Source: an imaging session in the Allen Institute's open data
# One cell answers the whole neighbourhood: upper motor cortex on a mouse's first day with a brain-computer interface

When a flash of light made a few neurons burst in this patch of motor cortex, the cells around them became briefly quieter, out to about 300 µm. One of the 50 cells monitored did the opposite. It was excited from 30 of the 31 sites tested between 50 and 250 µm away. Among the other 49, reliable excitation from beyond 50 µm appeared in only six of about 2,290 pairings. This cell, called the listener below, behaves as one would expect of an inhibitory neuron that gathers local excitation, though its type is unknown. Yet it barely noticed when a single neighbour burst of its own accord.

The flashes came before and after the mouse's first attempt at earning water with the activity of a single neuron. The mouse collected water on 36 of 40 trials, but that neuron learned nothing measurable. The session therefore shows the circuit before it has gained control: sparsely active, quick to inhibit itself, and far more concerned with drinking than with the task.

## The circuit and the experiment

Layer 2/3 of motor cortex holds excitatory pyramidal cells, which contact one another sparsely, and a minority of inhibitory interneurons, which connect densely with the cells around them. A pyramidal cell can thus excite a few partners directly and inhibit many more by way of interneurons. The balance decides whether local activity spreads or dies out.

The mouse was a head-fixed female, four and a half months old. A two-photon microscope imaged primary motor cortex 150 µm below the surface, about 58 times a second. A virus supplied the calcium indicator jGCaMP8s without regard to neuron type. A transgene supplied the light-gated channel ChRmine, and a second green indicator, to cells of the glutamatergic Slc17a6 lineage. Inhibitory cells should therefore be visible but not directly excitable by light. Activity is given here as the percentage change in a cell's fluorescence, an indirect measure of firing.

In each of two 19-minute mapping periods, a second laser delivered about 1,000 flashes, each shorter than a tenth of a second. Every flash was aimed at one of 50 hand-picked cells while all 50 were monitored. (The log lists four cells per flash, but the responses show one site.)

Between these periods came the task, under ten minutes long, during which 492 neurons were followed. A tone opened each trial. The fluorescence of one chosen cell, the conditioned neuron, then drove a water port towards the mouth, and a lick released the water.

Distances assume a field about 830 µm wide. This fits the size of the cell bodies, but the recorded calibration would make every distance twice as large.

## A local burst quiets the cells around it

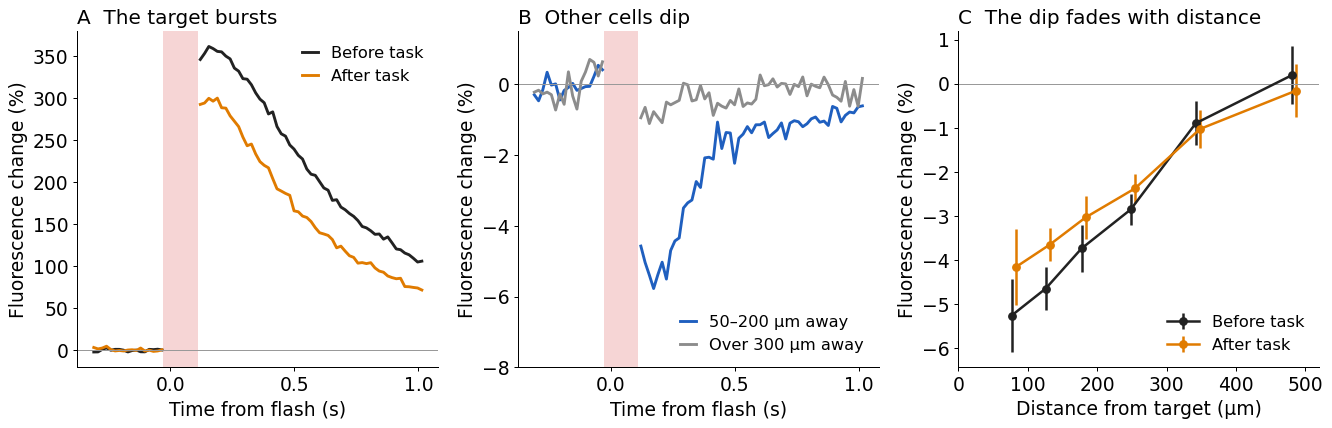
The flashes drove 36 of the 50 targets strongly. In the first mapping period these cells brightened by a median of 335%, and they more than doubled their fluorescence on 99% of flashes. (The pink band in the figure covers the moment when stimulation light contaminates the signal.) The light also caught close neighbours. Cells within 25 µm of the target were excited in 18 of 25 pairings, those at 25–45 µm in 10 of 64, and those at 45–60 µm in none of 73.

Farther out, the sign reversed. Setting the listener aside, cells 50–200 µm from the target dimmed by an average of 4.5% in the first period and 3.6% in the second. The dip was deepest about 0.2 s after the flash began and had mostly recovered by 0.5 s. It shrank to between 2% and 3% at 200–300 µm and to about 1% at 300–400 µm, and beyond that it was gone. Of the 49 cells, 26 were suppressed in both periods and none was excited on average. The most active third lost about 8% and the least active third 2%, as expected if ongoing firing was interrupted.

Each cell tended to dip more for near targets than for far ones, which a startle or a disturbance of the light detector would not produce. The size of the stray-light signal did not predict the dip either.

The suppression cannot be credited to single neurons, however. Flashes at targets that responded poorly suppressed the surroundings almost as well as flashes at strong ones, by 3.5% against 4.2%. Each flash probably fired a small cluster, including unseen cells above and below the imaged plane.

The likely mechanism is feedback inhibition: the cluster excites interneurons, and these interrupt ongoing firing nearby. A similar suppressive surround is known from single-cell stimulation in auditory and parietal cortex (Khoury, Ferrone and Runyan, 2025). Here, on average, inhibition outweighed excitation, or matched it, at every distance beyond the reach of the light. The exceptions were few but could be large: four sites each raised one cell 270–420 µm away by about 25–80%, whether through synapses or stray light. About 20 flashes per target would miss weak excitatory links.

## The listener gathers input from a wide territory

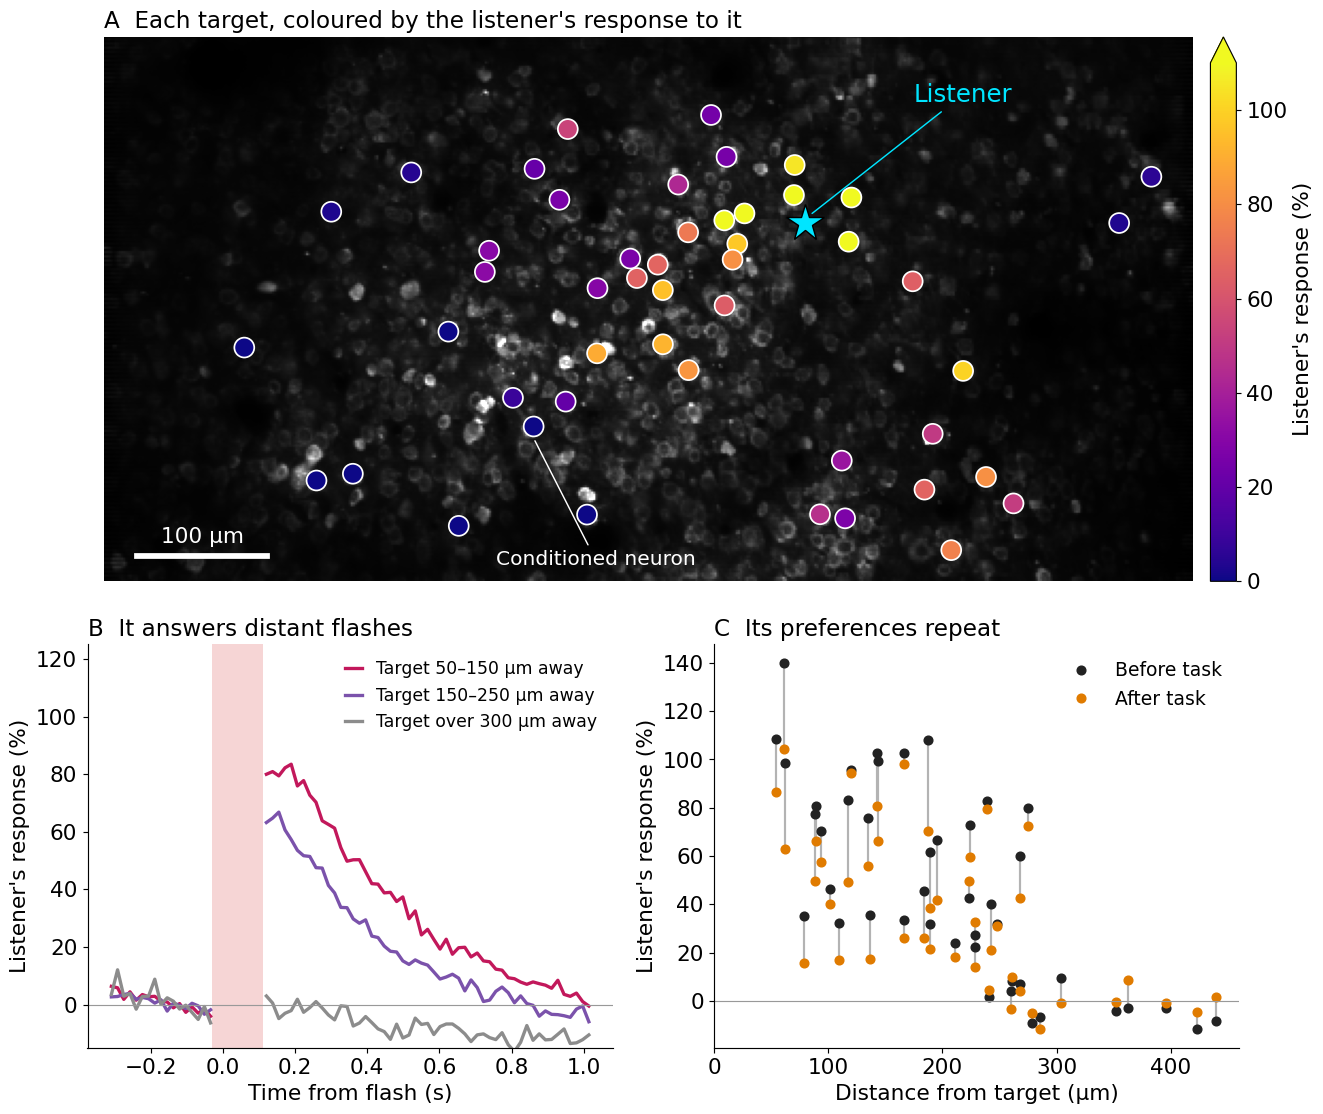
The listener brightened by an average of 68% for targets 50–150 µm away and by 45% for targets 150–250 µm away. Two of seven targets at 250–300 µm still excited it, and none of the six beyond did. Its territory was thus about the same size as the zone of suppression. Within 250 µm it answered roughly four flashes in five with a rise of more than 20%, and the response was already near its peak when the stimulation light cleared.

Distance was only part of the rule. Two targets, both about 165 µm away and both strongly driven, raised its fluorescence by about 100% and 30%. Such preferences were stable. Its responses to 44 distant targets before the task matched those after it with a correlation of 0.96, and the match remained near 0.9 with the effect of distance removed. Each site had its own characteristic strength of access to this cell.

Aiming at the listener itself gave a rise of only 136%, no more than aiming at several of its close neighbours. This suggests that it has little or no light-gated channel and is driven through synapses.

The best guess is that it is a somatostatin interneuron. Other work shows that pyramidal synapses onto these cells are unreliable for a single spike but strengthen during a train. Single spikes recruit parvalbumin interneurons and have little effect on somatostatin cells, whereas trains can recruit somatostatin cells and so inhibit nearby pyramidal cells (Jouhanneau, Kremkow and Poulet, 2018, and earlier studies cited there).

No marker confirms that identity. Light striking the cell's own dendrites is not strictly excluded, though its modest response to a direct hit argues against it. Nor is there good evidence that this particular cell causes the suppression. On repeated flashes at the same site, a larger listener response went only faintly with a deeper dip (correlations of −0.11 and −0.06 in the two periods, the second within chance). If it is an interneuron, it is presumably one of many sharing the work.

## Natural firing is sparse, and single neighbours do not rouse the listener

During the task, the median neuron produced 2.0 clear calcium transients a minute. In a typical second about 4% of neurons produced one, and in the busiest second 13% did. The most active tenth of the cells supplied 32% of all transients. These are lower bounds on firing, because small events are lost in noise.

The flashes were far outside this range. An evoked burst was typically four to five times the size of the same cell's ordinary transient. In 35 of the 36 strongly driven cells, the average evoked burst exceeded the largest natural one in the whole task.

Strongly driven cells 50–250 µm from the listener produced 188 large natural bursts, averaging 190%, two fifths of them from one cell. After these the listener changed by 2%, within chance, although flashes at the same cells raised it by about 70%. It also followed the summed activity of its neighbourhood less closely than four fifths of the other neurons did. Behaviour could still drive it hard. Nine times it rose by 80–155%, as much as after an effective flash, and eight of those rises came within two seconds of a first lick.

The listener may have a high threshold, crossed by very intense firing or by several cells firing together. Synapses that strengthen during a train would give it one. But the flashes do not show that the targeted cells contact it at all. Four sites in the same range whose targets responded poorly still raised it by 31%, against 55% for the strongly driven sites. Its real inputs may be unseen cells caught by the same light.

## The conditioned neuron fired after the water

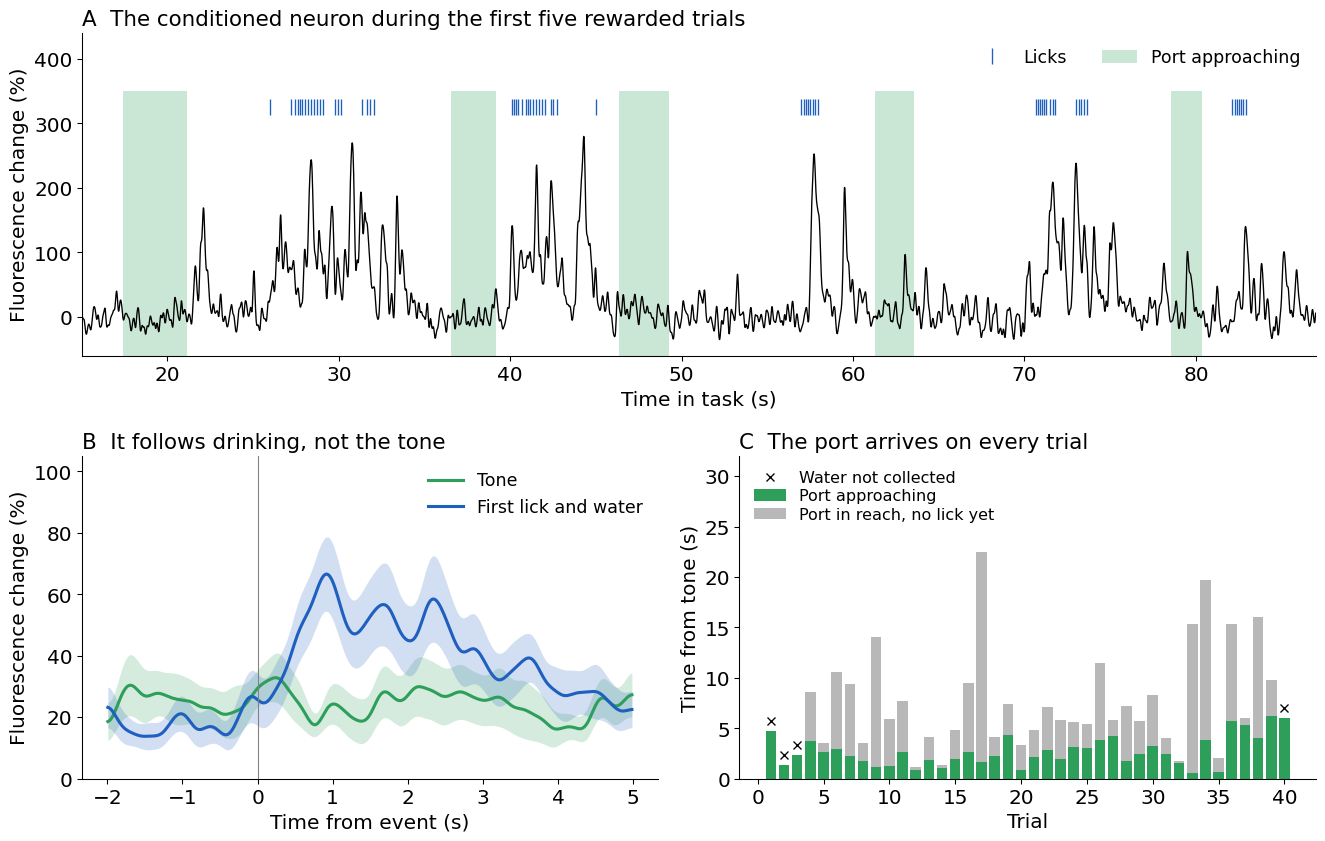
The conditioned neuron was among the most active 1% of cells, with about 18 transients a minute. Its timing was of little use for the task. Its fluorescence averaged 25% above baseline in the two seconds before the tone and 25% in the two seconds after. In the two seconds after the first lick it averaged 48%, peaking about a second into drinking. Its activity after the tone did not grow across trials (rank correlation −0.07).

The port nevertheless arrived on all 40 trials, after a median of 2.5 s. The threshold for moving it lay so close to the cell's resting fluorescence that noise crossed it in about a third of the images taken while the cell was quiet. Bursts hurried the port along, but on about ten trials it completed its journey without any detectable transient. The cell's drive on the port after the tone was no greater than at arbitrary moments. The experimenter twice lowered the gain, which may explain the slower late trials. Three of the four unrewarded trials came at the very start, when only one second was allowed for a lick, and the fourth was the last, when the mouse quit.

The mouse was also slow to collect. It waited a median of 3.4 s after the port arrived, and once 21 s. Any burst that had helped move the port was usually seconds old when the water came.

In a larger study of this task, conditioned neurons roughly doubled their activity within 40 trials, and most port movement fell in the last second before reward (Daie and colleagues, 2026, preprint). Here, water came whether or not the cell fired, and it came late. Both facts would weaken any mechanism that strengthens recently active synapses at the moment of reward. This is a plausible reason for the absence of learning, although eight minutes of participation on a first day may simply be too little.

The cell was not a simple tongue neuron either. For nine consecutive rewards in mid-session its response all but vanished, averaging 5% against 63% for the other rewards, while the mouse went on licking. It may follow a posture or a forelimb movement that often accompanies drinking.

## Drinking excites one group and quiets another

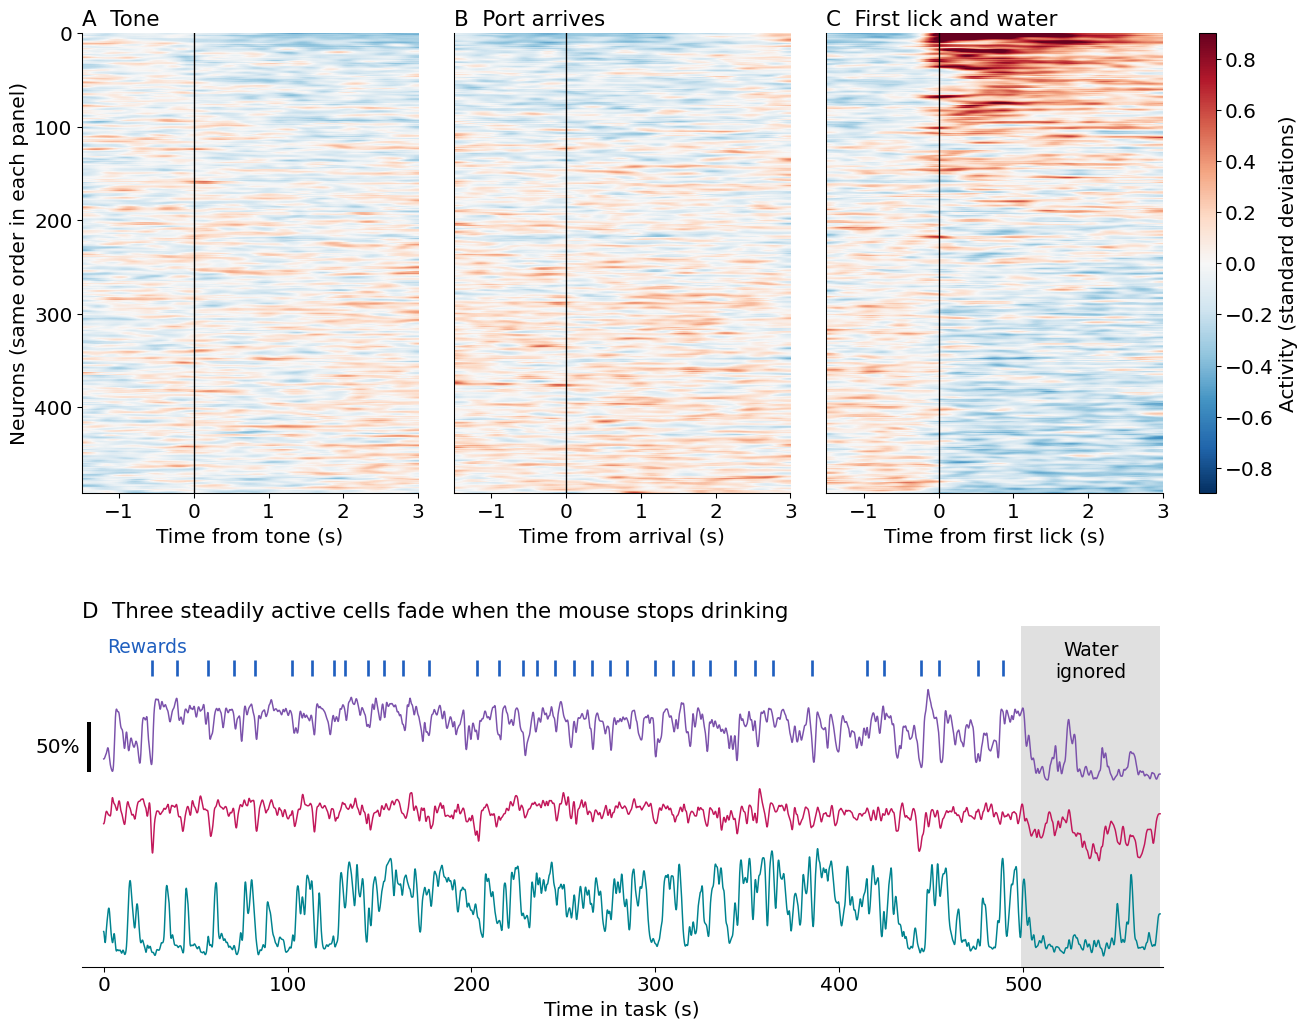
The long, variable wait had one benefit: it separated the tone, the port's arrival and drinking in time, though licking and water always came together. About five of the 492 neurons would appear to respond to any event by chance. Seventeen responded at the start of the trial, when the port withdrew and the tone sounded. Five responded to the port's arrival. In the first second of drinking, 149 responded, with 93 (19%) excited and 56 (11%) suppressed. The figure orders the cells by their drinking response on half the rewards and shows the other half.

Thirty-eight cells were already active before the tongue touched the port, rising from about 0.4 s beforehand. Water cannot have triggered them, so they probably help prepare or accompany the movement. The excited cells as a whole peaked a median of 0.55 s after contact. They were scattered among the others, with no clustering within 50 µm. Most were unreliable: the median excited cell gave a clear transient on 19% of rewards, and the best did so on 83%.

Suppression set in at about the same time but lasted longer. From one to three seconds after contact, 107 cells (22%) were suppressed and 79 (16%) excited, and the population's mean activity was essentially back at its earlier level. Drinking mainly changed which cells were active.

Licking also shifted the brain by about a micrometre, which can imitate suppression. Discounting everything that varied with image movement, which removes some real activity too, left about 70 of the 93 early excited cells and at least 60 late suppressed ones. The number suppressed early is less certain. Firing did fall, however: suppressed cells picked on half the rewards produced about 70% fewer discrete transients on the other half, both early and late. Background fluorescence from surrounding tissue did not explain either sign of response.

The excited cells may recruit the same kind of inhibition that the flashes exposed. Alternatively, the suppressed cells may lose an input that was present while the mouse waited. The excitation itself weakened by about 30% from the first ten rewards to the last ten, as licks per reward fell from 12.5 to 6.8, a pattern that would fit waning interest in the water.

## Three steadily active cells faded when the mouse quit

Of the 14 targets that light drove poorly, 11 also lacked the sharp, isolated transients typical of pyramidal cells. Only two of the 36 strongly driven cells lacked them. Some of the 11 may just be dim, but steady activity without a light response is what one expects of interneurons in this mouse.

Three of them stood out (panel D above). They held a high, fluctuating level through much of the task, and two of them dipped during drinking on 28 of the 36 rewards. Then, on the last trial, the mouse left the port untouched for 76 s. All three fell within about a second of one another, some 14 s after the final reward, and settled 29%, 39% and 50% below their task levels. The median monitored cell did not change, and image movement accounted for little of the fall. The three were also dimmer during rest before and after the task.

They lay hundreds of micrometres apart, so a shared signal related to arousal is a plausible cause. Some interneuron classes, notably those containing vasoactive intestinal peptide, are known to follow arousal. All three were among the six cells most suppressed by the flashes, but so were three very active cells that light drove strongly, so this says little about their type. The finding rests on one episode of quitting, noticed after the fact and without a pupil measurement. One of the three was also often low early on, while the mouse was still drinking.

## The task left the map of influence much as it was

After the task, all 36 strongly driven targets responded less, by a median of 19%. The listener's response fell by 23% and the surrounding suppression by about a fifth. No change at synapses is needed to explain this. Resting fluorescence had risen by 12%, which alone accounts for about half of each decline, and direct responses ran down by about a tenth within each mapping period.

The conditioned neuron was not singled out. Its direct response fell by 18%, like the others. Distant flashes suppressed it by 3.5% before and 4.9% after, a difference within noise, and its own effect on other cells did not detectably change. Daie and colleagues found that local influences do change from one day to the next when mice learn this task. The stability here fits a session without learning, though a map of 50 cells would miss small changes.

All of this comes from one field in one mouse. The most direct test of its central suggestion would be to label somatostatin cells in such a mouse and ask whether they are the listeners, and then how many spikes, from how many neighbours, it takes to make one respond.

